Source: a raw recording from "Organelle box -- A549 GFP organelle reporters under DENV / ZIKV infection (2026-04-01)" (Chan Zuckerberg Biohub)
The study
Live A549 human lung adenocarcinoma cells, each well carrying one GFP-tagged organelle marker (SEC61B, TOMM20, EEA1 or CLTA), were imaged in 3D every 6 h on a spinning-disk confocal, uninfected or infected with dengue or Zika virus, two replicate wells each.

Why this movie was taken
It is one of 18 dengue-infection fields with the CLTA marker (well D4); other fields cover uninfected and Zika wells, for comparison. It was not chosen for what it shows and may be uneventful. Left: GFP-tagged CLTA, a marker for clathrin-coated vesicles, as the archive's maximum projection, which may not span the whole cell depth; gamma 0.7, fixed contrast, brightest parts can saturate. Right: label-free phase, one plane, reconstructed from brightfield. There are only 4 frames, at 0, 6, 12 and 18 h after the first; filming began a few hours after virus was added, exact delay and dose not given. Scale 0.352 µm per pixel. No channel reports which cells are infected. Cells can move, divide or detach unseen between frames; bleaching, drift and focus are uncorrected.

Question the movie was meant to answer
In a well given dengue virus, do the distribution or brightness of the clathrin marker, and the shape, number or condition of the cells, change over 18 h, and if so how?

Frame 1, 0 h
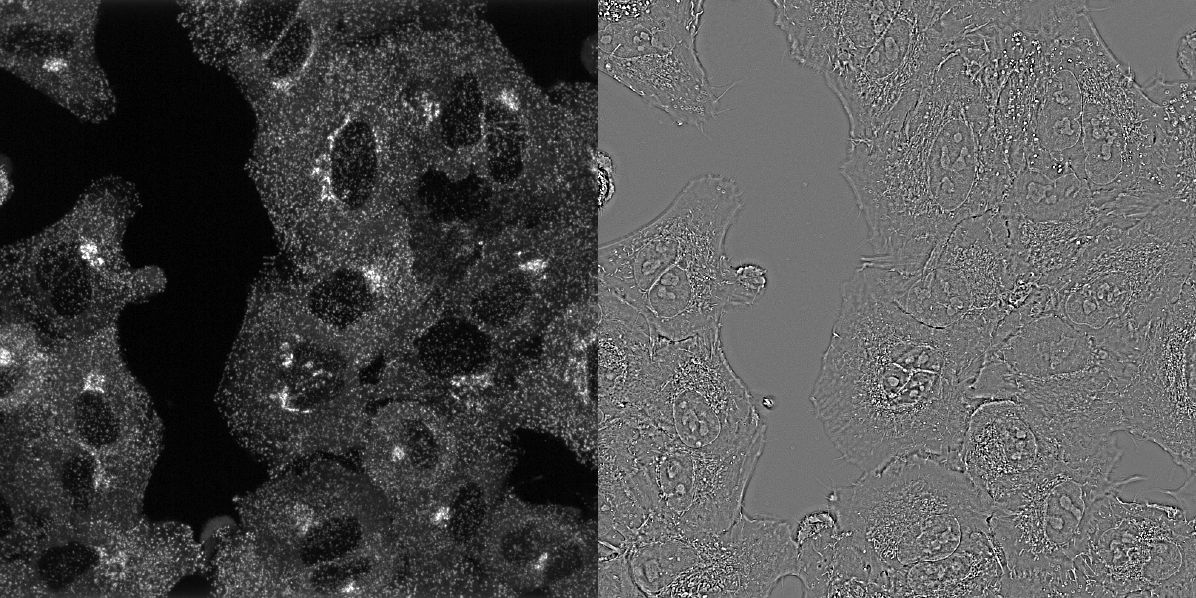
These A549 lung epithelial cells carry GFP on clathrin light chain A, a subunit of the coat that bends membrane into vesicles. At the plasma membrane, coated pits normally form and pinch off within a minute or so, bringing receptors into endosomes; at the trans-Golgi network and endosomes, clathrin sorts cargo such as lysosomal enzymes. Both pools are evident here: fine puncta pepper each cell out to its edges, and brighter clusters sit beside most nuclei, probably trans-Golgi and nearby endosomes. Nuclei exclude the marker, so puncta across them probably lie on membrane above or below.

In other work, dengue enters several cell types through clathrin-coated pits (PMC2592694), though not every strain and cell type needs them (PMC4607419); it replicates on remodelled ER and matures through the trans-Golgi. The experiment therefore asks whether infection alters either clathrin pool or the cells' health.

At this point, hours after virus addition, the cells mostly look healthy: flat, spread and joined in sheets around open gaps, with distinct nuclei and nucleoli. They already vary. One cell bordering the main gap has a nucleus split by deep clefts into several lobes, each with nucleoli, and its bright clathrin is broken into patches and strands around and between them; a neighbour keeps one compact cluster, and a left-hand cell bears a rounded bulge with diffuse CLTA. None of this identifies infected cells.

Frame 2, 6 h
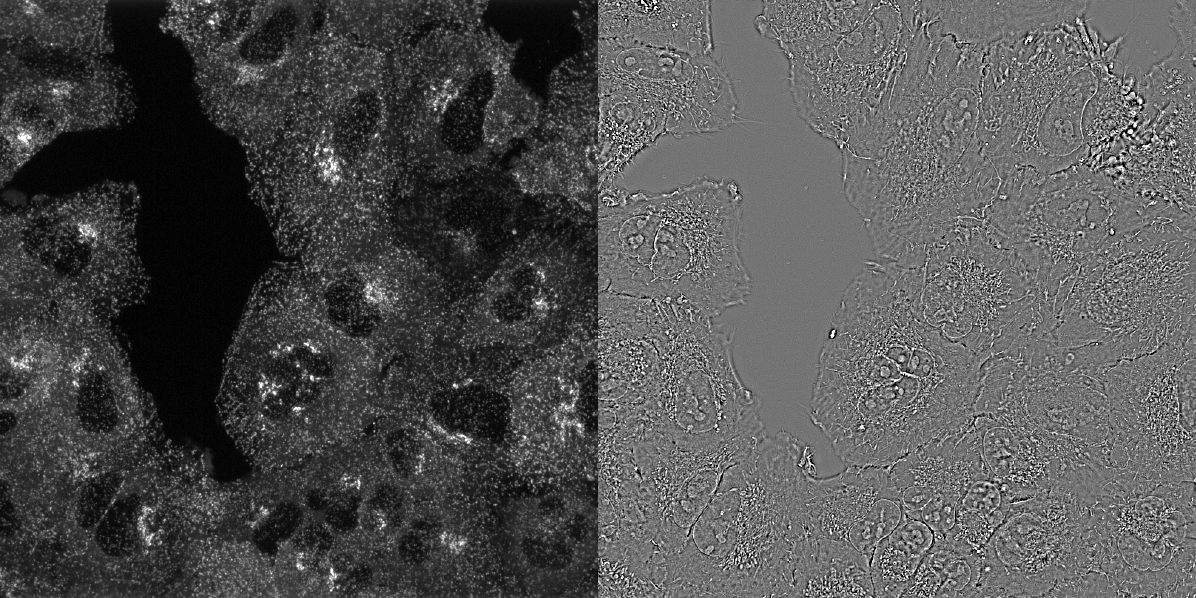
The sheet is closing its gaps, with cells spreading and migrating rather than dying: open ground falls from about 21% to 14% of the field, and a second gap at lower right has filled. The upper-left cells have spread further into the open area, and the left-hand cell has widened into a broad, puncta-rich sheet. Its bulge is gone, so it was probably a transient bleb or protrusion, not early death. At the upper-right gap, a cell border has become thick and rough in phase and a CLTA-bearing lobe overlaps the next cell, perhaps ruffling or overlap as cells meet. Near the bottom, at least five smaller, closely spaced nuclei now sit where about two larger ones were. Division is likely, but migration is possible and no mitosis was caught.

Both clathrin pools persist: puncta still reach cell edges, consistent with continuing coat assembly there, and most cells keep a juxtanuclear cluster. Some clusters look looser, while the arc beside one upper nucleus has gathered into a patch, probably Golgi and endosomes repositioning as cells move.

The gap-edge cell keeps its lobed nucleus and its scattered bright clathrin around and between the lobes. Clathrin threaded among nuclear lobes also occurs in uninfected wells of this experiment, so this pattern needs no infection. No shared, infection-like change is evident.

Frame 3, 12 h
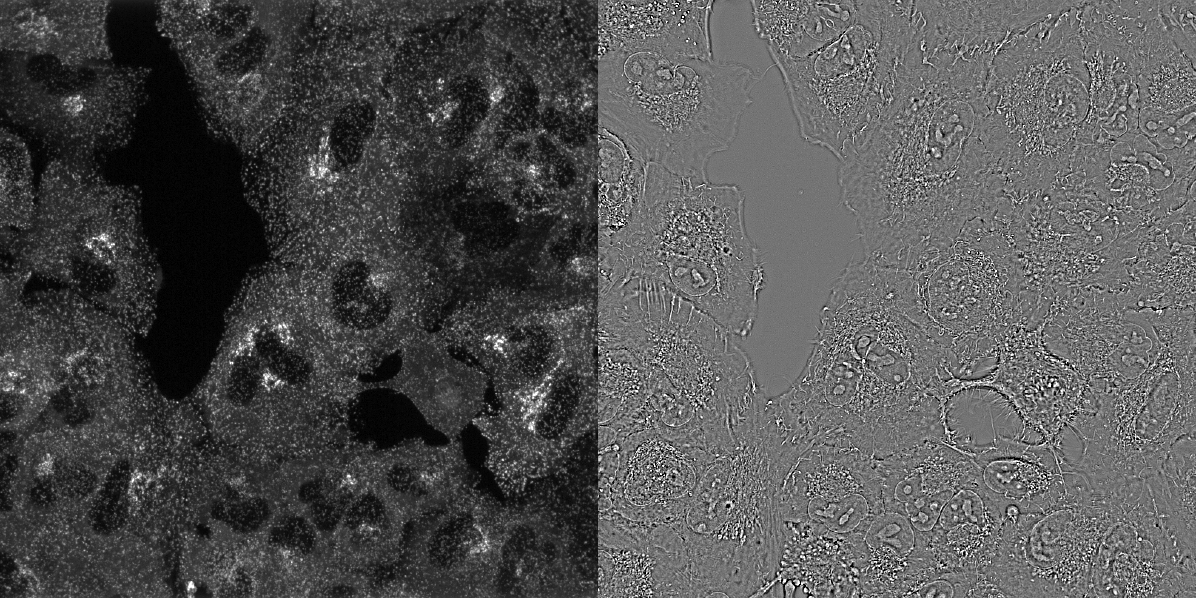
The sheet keeps closing its original gap but has opened a new, local one. Cells have met across the gap's lower end, the upper-right gap has filled, the side branch at left has nearly closed, and the upper-left cell pushes a thin lamella forward.

Right of the gap-edge cell, one cell has pulled in from its neighbours, leaving holes spanned by thin retraction fibres. It stands about where a flat cell with a very large nucleus and an arc of bright clathrin lay at 6 h, and is probably that cell. It has lost the dark nuclear outline and the bright cluster; its CLTA is mostly diffuse, with puncta still numerous but dimmer than in its neighbours, and a haze about 7 µm wide lies over coarse central granules in phase. This fits mitosis best: nuclear breakdown ends marker exclusion, the Golgi disperses, and in other work clathrin binds the spindle (PMC2518958). Another field of this experiment holds a similarly angular, fibre-tethered cell with two CLTA hazes flanking a dark plate, so incomplete rounding does not argue against division. No plate or paired poles are resolved here, so injury remains possible.

Elsewhere both clathrin pools persist. The gap-edge cell's scattered patches have gathered into a cap and a cluster between nuclear profiles, so that scatter was not progressive. One contracted cell is not a field-wide infection response.

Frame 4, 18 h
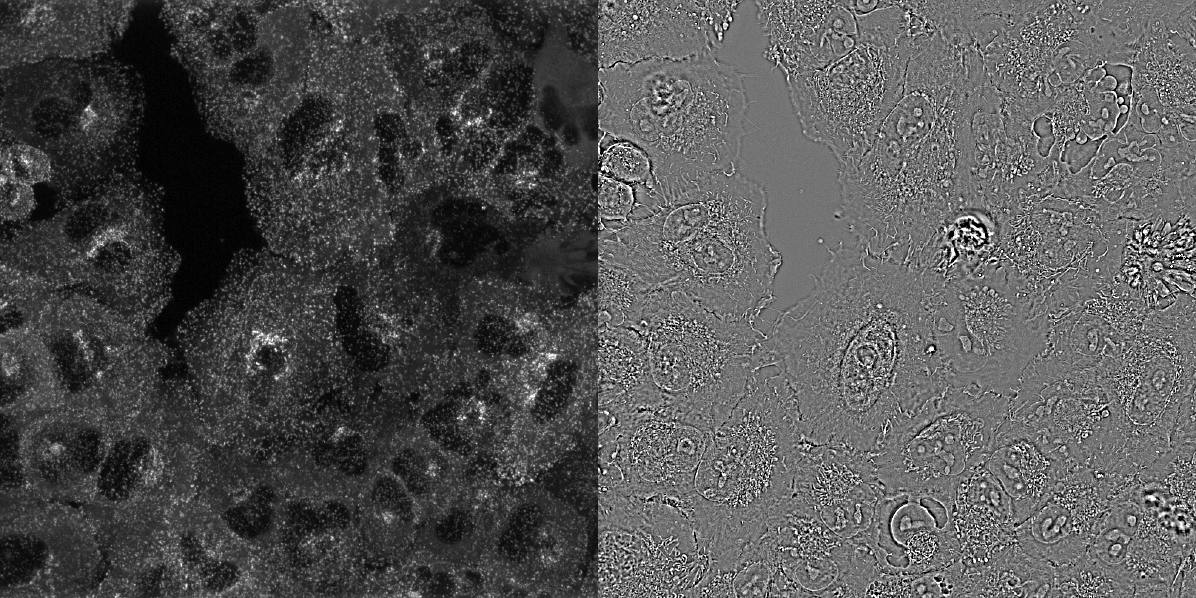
The sheet keeps repairing itself: gap-edge cells have spread until about 6% of the field is open, and the holes around the contracted cell have closed. In its place lies a flat cell with an irregular nucleus, small dark satellites and a bright clathrin cluster. It may have respread, perhaps after an abnormal division, but the link is unproven. At the left margin, where one thick cell stood at 12 h, two small rounded cells sit side by side, each with puncta and a bright bar of CLTA, probably daughters.

Two areas at the right margin have lost almost all clathrin puncta, though overall CLTA brightness has barely fallen from 12 h. Neighbours stay sharply punctate, so focus is an unlikely cause; clathrin has probably left its coats for the cytosol, unless different cells moved in. One has clear-cut dark nuclei and looks ordinary in phase; the other matches a rough, fan-shaped body, perhaps a dying or detaching cell. Elsewhere, phase-clear, sharp-edged spaces border nuclei near the upper right and bottom, possibly vacuoles, and compact refractile bodies may be dying cells or debris.

Most cells keep both clathrin pools, though clusters are looser and dimmer, a fading also seen in uninfected fields. In what is probably the gap-edge cell, cap and cluster now form a ring around a small dark centre.

Over 18 h, then, migration and local remodelling dominate; loss of puncta is confined to a few cells and cannot be assigned to dengue without an infection marker.

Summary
Clathrin coats form at the plasma membrane for endocytosis and at the trans-Golgi and endosomes for sorting. GFP-CLTA shows both pools at 0 h: fine puncta reaching cell edges and brighter clusters beside most nuclei. Dengue uses parts of these pathways in other work, but no infected cell can be identified here.

The sheet mainly spread and closed its gaps, from about 21% of the field to 6%. At 6 h edge cells had advanced, and smaller, closely packed nuclei near the bottom suggested division. By 12 h the main gap's lower end had closed, while one cell, probably in mitosis, had contracted and opened holes; by 18 h these had closed and a flat cell with an irregular nucleus lay there. Two rounded neighbours at the left margin at 18 h were probably daughters. Also at 18 h, two areas at the right margin had lost almost all puncta while keeping diffuse CLTA. Refractile bodies may mark death or debris.

Most cells kept both clathrin pools, while juxtanuclear clusters gathered, loosened and shifted, probably as the Golgi and endosomes moved with the cells.

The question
The movie answers partly. Clathrin distribution changes cell by cell: one gap-edge cell, its nucleus already lobed at 0 h, has scattered clusters at 0 and 6 h, gathered ones at 12 h and probably a ring at 18 h. Average CLTA brightness per cell area stays level, but clusters fade: the brightest signal falls by about a quarter, against 15–26% in three uninfected fields. Cluster area falls by two-thirds, as in one uninfected field but far more than in the other two. Gap closure, mitosis and lobed nuclei also occur without virus, so none of these points to dengue. The clearest candidate effect is loss of puncta from two areas, about 450 and 215 µm², at 18 h. The three uninfected fields held no smooth area above about 60 µm², whereas a field from the other dengue well held a larger one, also at 18 h. That is suggestive, but fields are few and Zika wells were not compared. No widespread cell loss appears. Without an infection marker, cause remains open.

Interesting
1. At 18 h two areas at the right margin lose clathrin puncta but keep diffuse, nucleus-excluded or streaky CLTA. In the other dengue well, one flat cell had puncta and a cluster at 12 h and neither at 18 h. Coats may disassemble, or fail to re-form, as cells are stressed or dying; the intact dark nuclei argue against simple release of free GFP, which would enter them. Confidence is high for the loss, low for cause. Membrane-integrity and ATP reporters, an adaptor marker and dengue-antigen staining would test this, with counts across all wells.

2. The contracted cell at 12 h pairs loss of its nucleus and cluster with dimmed puncta and a central haze, like a mitotic cell in another field. The irregular nucleus there at 18 h might reflect faulty division. Confidence is moderate for mitosis, low for outcome. Imaging every few minutes with a DNA dye would separate division from injury.

3. At 18 h, sharp-edged phase-clear spaces flank nuclei near the upper right and bottom, and CLTA is weak over them. The bottom rounded body holds nucleoli, so it is probably a nucleus pressed by vacuoles, though overlapping cells could look similar. Confidence is low. 3D membrane imaging with ER and lysosome markers would test this, alongside counts in uninfected wells.

